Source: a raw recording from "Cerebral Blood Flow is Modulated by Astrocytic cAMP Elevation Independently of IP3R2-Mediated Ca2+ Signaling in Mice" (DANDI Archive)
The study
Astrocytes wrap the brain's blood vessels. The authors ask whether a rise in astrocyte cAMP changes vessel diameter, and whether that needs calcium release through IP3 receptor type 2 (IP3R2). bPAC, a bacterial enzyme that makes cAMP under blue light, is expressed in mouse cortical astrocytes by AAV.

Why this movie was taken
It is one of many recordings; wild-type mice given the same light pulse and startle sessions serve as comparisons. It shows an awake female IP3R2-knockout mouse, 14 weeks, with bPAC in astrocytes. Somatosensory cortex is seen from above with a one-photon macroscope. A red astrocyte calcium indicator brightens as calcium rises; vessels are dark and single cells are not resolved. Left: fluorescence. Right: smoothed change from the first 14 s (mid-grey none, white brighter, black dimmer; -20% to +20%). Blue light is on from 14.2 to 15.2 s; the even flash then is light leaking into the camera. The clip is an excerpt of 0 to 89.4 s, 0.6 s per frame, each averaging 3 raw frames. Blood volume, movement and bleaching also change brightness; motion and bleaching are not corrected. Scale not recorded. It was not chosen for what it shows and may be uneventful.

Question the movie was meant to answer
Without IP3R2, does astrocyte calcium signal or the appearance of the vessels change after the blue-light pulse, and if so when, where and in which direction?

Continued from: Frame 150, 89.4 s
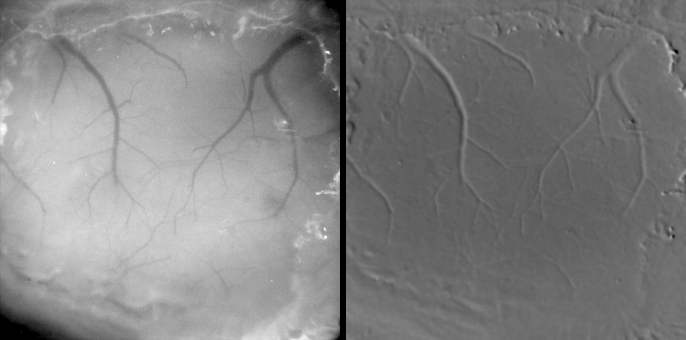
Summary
Astrocytes press endfeet against cortical vessels, where calcium and cAMP signals could influence vessel tone. In this mouse they lack IP3R2, a major calcium-release channel. At rest (0 to 13.8 s), tissue and vessels showed only swings of about 2%. Blue light, which should drive bPAC to make cAMP, masked most of the signal at 14.4 and 15.0 s. A glow of 7-8% in the left and lower cortex remained at 15.6 s, grew to about 13% by 16.8 s, was half gone by 19.8 s and almost gone by 23.4 s. Its growth in darkness suggests an astrocyte calcium rise.

The left trunk darkened from 17.4 s to about 19.2 s, roughly twice as deeply as at rest, then vessels turned faintly lighter on and off from 22.2 s. Slow dips of 3-5% followed, probably from blood volume and bleaching. A probable head movement at 61.8 s left the whole view displaced to the end, 89.4 s. No second transient appeared.

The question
This movie answers the question partly. A fluorescence transient follows the pulse without IP3R2: it is upward, is clear by 15.6 s, peaks at 16.8 to 17.4 s and is strongest in the left and lower cortex. Calcium is the likeliest source. A photoeffect on the indicator may add to the first frame, but in R-GECO1 it fades with a half-life under a second (PMC3586699). Flash-evoked arousal is not excluded, yet this mouse's startle session shows no brightness change above about 1%. Two other knockout mice gave a similar rise of about 7%, and one wild-type mouse rose as much but decayed more slowly; a repeat in this mouse gave under 5%, with no growth in the dark. The response is therefore variable, and its dependence on cAMP is untested without a no-bPAC control.

The vessel answer is weaker. The left trunk's darkening at 17.4 to 19.2 s suggests brief extra blood. Vessels in two other knockout mice darkened slightly at 17.4 and 18.0 s, barely beyond their resting range. Light alone can dilate arterioles (PMC5290324), so cAMP need not be the cause. No trunk visibly widened or narrowed, and displacement after 61.8 s hides small changes.

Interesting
First, the transient was almost over within about nine seconds of the pulse. In neurons, bPAC-made cAMP halves in about 10 s (PMC8522238), so cAMP was probably still raised. Calcium may respond to cAMP onset, or clearance may outpace entry. Confidence is moderate for the time course and low for the cause. Imaging a cAMP sensor with calcium, with light-only and bPAC-blocked controls, would test this.

Second, the response was graded, strongest in the left and lower cortex, but every region rose and fell in step. The resting swings have nearly the same map, and all five light-pulse recordings examined lean the same way. Uneven indicator expression, light or optics is thus likelier than regional differences between astrocytes. Confidence in the gradient is high, in a biological cause low. Mapping bPAC and indicator in the same tissue and repeating with shifted light would help.

Third, tissue and pial trunks lightened and darkened together in quick swings, as at 44.4, 55.2, 58.2 and 66.0 s, but the slow dimming of the tissue was not matched by darker trunks. Shared blood-volume swings over a slow bleaching or capillary drift would explain both. The vessels held their place and width before 61.8 s, so focus drift or movement is unlikely to be the main cause. Confidence is moderate. A haemoglobin reflectance channel with pupil and movement tracking would test it.

